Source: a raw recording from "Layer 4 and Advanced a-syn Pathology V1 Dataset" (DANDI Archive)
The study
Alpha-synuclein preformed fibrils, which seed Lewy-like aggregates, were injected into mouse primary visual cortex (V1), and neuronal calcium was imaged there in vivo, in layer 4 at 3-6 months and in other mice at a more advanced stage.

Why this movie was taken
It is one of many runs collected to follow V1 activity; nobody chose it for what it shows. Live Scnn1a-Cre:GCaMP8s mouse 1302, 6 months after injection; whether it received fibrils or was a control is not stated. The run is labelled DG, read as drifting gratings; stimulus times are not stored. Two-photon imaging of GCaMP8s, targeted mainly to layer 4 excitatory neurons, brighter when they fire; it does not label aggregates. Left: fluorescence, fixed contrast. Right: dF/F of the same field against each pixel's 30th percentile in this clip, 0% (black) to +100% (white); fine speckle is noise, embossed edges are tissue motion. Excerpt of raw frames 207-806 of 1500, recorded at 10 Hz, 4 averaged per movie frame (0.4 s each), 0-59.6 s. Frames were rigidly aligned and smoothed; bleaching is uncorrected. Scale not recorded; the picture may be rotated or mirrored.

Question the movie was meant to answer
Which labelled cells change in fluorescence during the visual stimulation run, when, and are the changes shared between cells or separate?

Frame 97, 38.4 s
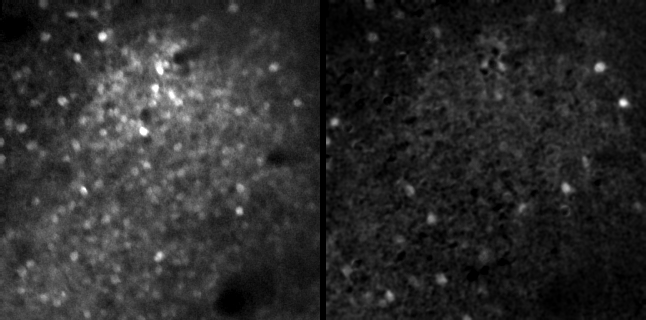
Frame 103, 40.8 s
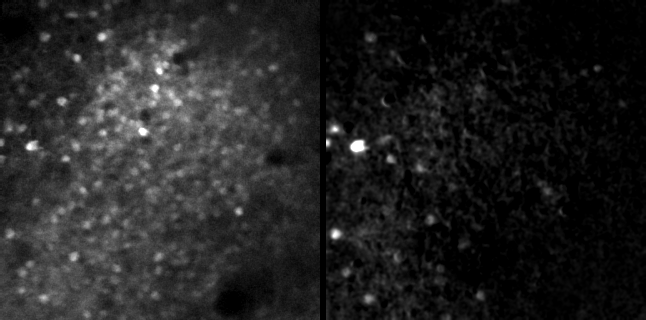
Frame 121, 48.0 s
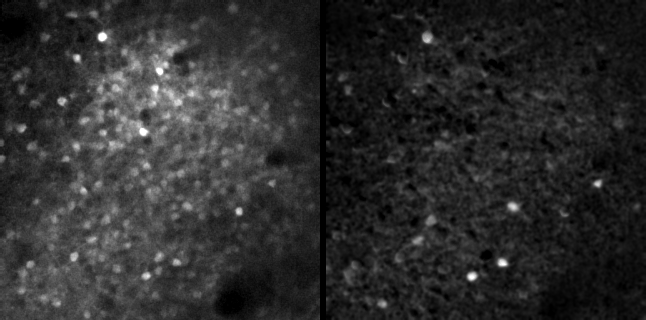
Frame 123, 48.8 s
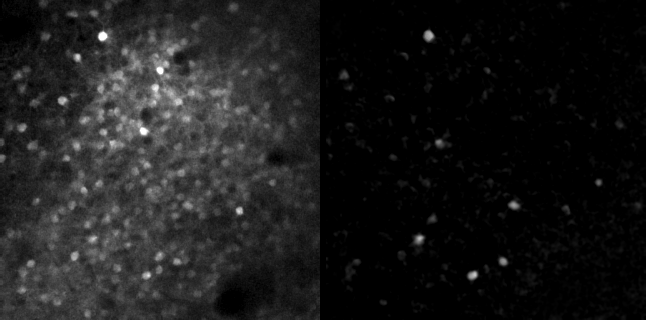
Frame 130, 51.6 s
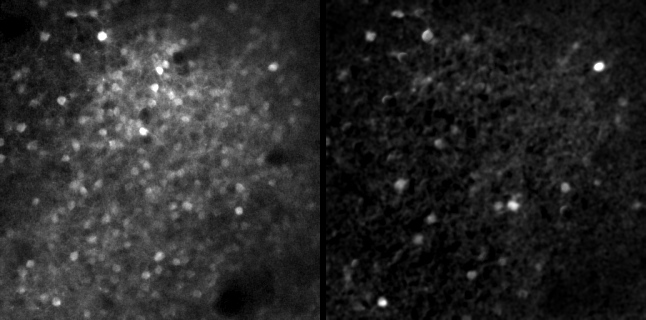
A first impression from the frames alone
A four-cell set spread across the field is co-active twice, about 17 s apart. Seen: at 34.0-35.6 s almost the only clear signals are these four somata plus the elongated lower-middle signal. Somata at matching positions are lit together again at 50.8-52.4 s, weakly up to about 54 s. Notes 9 and 13 describe the two episodes separately and do not link them. Relative strengths differ: the lower-left corner cell is weak at first and intense at 51.6 s, and the upper-left corner cell was already visible at 32.4 s, so onsets are not identical. Established: mouse V1 neurons with similar tuning are intermixed and can be recruited together by the same grating. Inference: this is a distributed co-tuned set or recurrent ensemble, and it includes no obvious spatial neighbours. The right-side cell was also active without the others near 20-22 s, so membership is flexible.

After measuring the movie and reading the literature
Scattered visual cortex cells repeatedly brighten together
Four nerve cells far apart in one mouse's visual cortex brightened together in two bursts about 16 seconds apart and were already weakly linked in the preceding half minute, but the recording cannot say what drove them.

Limits first. Stimulus times, behaviour and injection are not recorded, and neither other run of this mouse could be registered to this field. The four cells were therefore tested in one 60 s excerpt, and their cause is untested.

What is seen. Four somata, near the upper left, upper right, right and lower left, brighten together at about 33-38 s and again at 51-52 s, with a smaller joint rise near 54 s: 4 of 4 cells in 2 of 2 episodes. Footprints coincide within half a pixel, and peak dF/F is 0.5-1.2 against noise of 0.04-0.07. All four are up in 26 of 150 frames where shifted traces give 2.9.

Is it a lucky pick? Those frames chose the cells, and the two-window coincidence alone gives P = 0.07; a free search through shifted traces usually finds a quad nearly as correlated. The stronger test is 0-32 s, not used in the choice: mean r 0.56, reached by none of 20,000 shifts and 0.09% of random dispersed quads, and still positive with slow changes filtered out. Yet full four-cell co-activation then occurs in only 2 of 80 frames. The early link is weak shared fluctuation.

What needs correcting. The set is not four: at least four others follow it, one close to the upper-left member. Only 3 of the top 8 cells are shared between episodes. The elongated signal has its own time course, and onsets are staggered by over a second.

Could processing make it? Rigid alignment, smoothing and local averaging cannot link somata this far apart; the left panel does not use the dF/F baseline, and results hold without neuropil subtraction and after regressing motion and brightness. Averaging four frames (0.4 s) hides sub-second order, and the excerpt (600 of 1500 frames) limits the count to two main episodes.

Why (inference). Shared input or preference among scattered neurons fits weak tuning clustering (PMC4974656) and recurring V1 ensembles (PMC8376248, PMC11015011). Against it, onsets do not lock to the weak 4 s brightness rhythm, and a similar rhythm occurs in the spontaneous clip. Behavioural state remains a serious rival: the set follows jitter by about 3 s, and removing jitter lowers held-out r to 0.30-0.67.

Elsewhere. Distant-pair correlations persist between halves in 5 of 5 other movies, though strong persistent pairs exceed expectation in only 4.

Verdict. Observation confirmed with amendments; distributed co-activity supported, tuned or recurrent origin not established; an ordinary, already known kind.

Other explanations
1. Chance plus selection (about 0.05). For: the two-window coincidence is weak alone, five cells active in both against 2.3 expected, P(>=5) = 0.07; a search over shifted traces finds a best dispersed quad of r 0.67 on average against 0.70 here. Against: the objectively chosen five have held-out r 0.60; shifted selections reach 0.52 at the 99th percentile, 0.67 at maximum.

2. Behavioural state acting on a subset (about 0.3 as main driver). For: the set weakly follows tissue jitter by 2.4-3.2 s (r 0.31); a whole-field motion frame at 32.4 s precedes episode 1 (stills). Regressing lagged jitter lowers held-out r to 0.30-0.67. Against: all-time r stays 0.52-0.81 after that regression; correlation with the population mean is near zero (-0.03 to 0.17); episode 1 falls in a brightness trough and episode 2 near a peak. Jitter is a poor proxy and there is no behaviour record, so not excluded.

3. Focus, motion or neuropil artefact (about 0.02). Against: compact somata in the seed map and the regressions above.

4. Fibril-induced hypersynchrony (below 0.05; unassessable): injection unknown, no vehicle comparison, persistent pair correlations in every movie opened.

5. Recurrent ensemble without shared stimulus drive (about 0.15-0.2). Compatible; needs stimulus identity and the same cells in spontaneous activity.

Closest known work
Nearest: PMC8376248 (passages opened): coactive ensembles in mouse V1 L2/3, spontaneous and during drifting gratings, tested against circular-shift surrogates and mapped in space. Same: coactive sets recurring within a session. Differs: L2/3, single-direction gratings, tracked for weeks. Left as new: only one more example, in a Scnn1a-Cre GCaMP8s mouse, with no new principle.

PMC11015011 (passages opened): grating-evoked V1 L2/3 ensembles with spatially heterogeneous members and high orientation selectivity. Differs: layer, known stimulus identity.

PMC4974656 (passages opened): tuning similarity only weakly clustered, length constant about 38 um, so similarly tuned cells can lie far apart. Tests tuning, not co-activation.

PMC4460189 (passages opened): correlated excitatory subnetworks in V1 L2/3. Differs: deprivation study.

PMC8643497 (passages opened): after striatal fibril seeding, S1 pairwise correlations were raised during whisking, not at rest. Differs: S1, group comparison; relevant only if this mouse got fibrils.

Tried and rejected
Stimulus cadence from onsets: no 4 s locking in the main movie. Global-brightness rhythm: weak and also in the spontaneous clip. Field matching to two other runs of the mouse: failed. Population-vector match of the episodes: r 0.37, shift P 0.0012, but many members differ; top-8 overlap only 3 of 8 (null 0.7, P 0.017). Jitter as behaviour proxy: explains part only. 'Exceptional quad': rejected, since other quads here (0.84) and in the other movies (0.78-0.90) score higher. Could not be run: the full 1500 raw frames, grating identity, behaviour, the same cells in spontaneous activity.

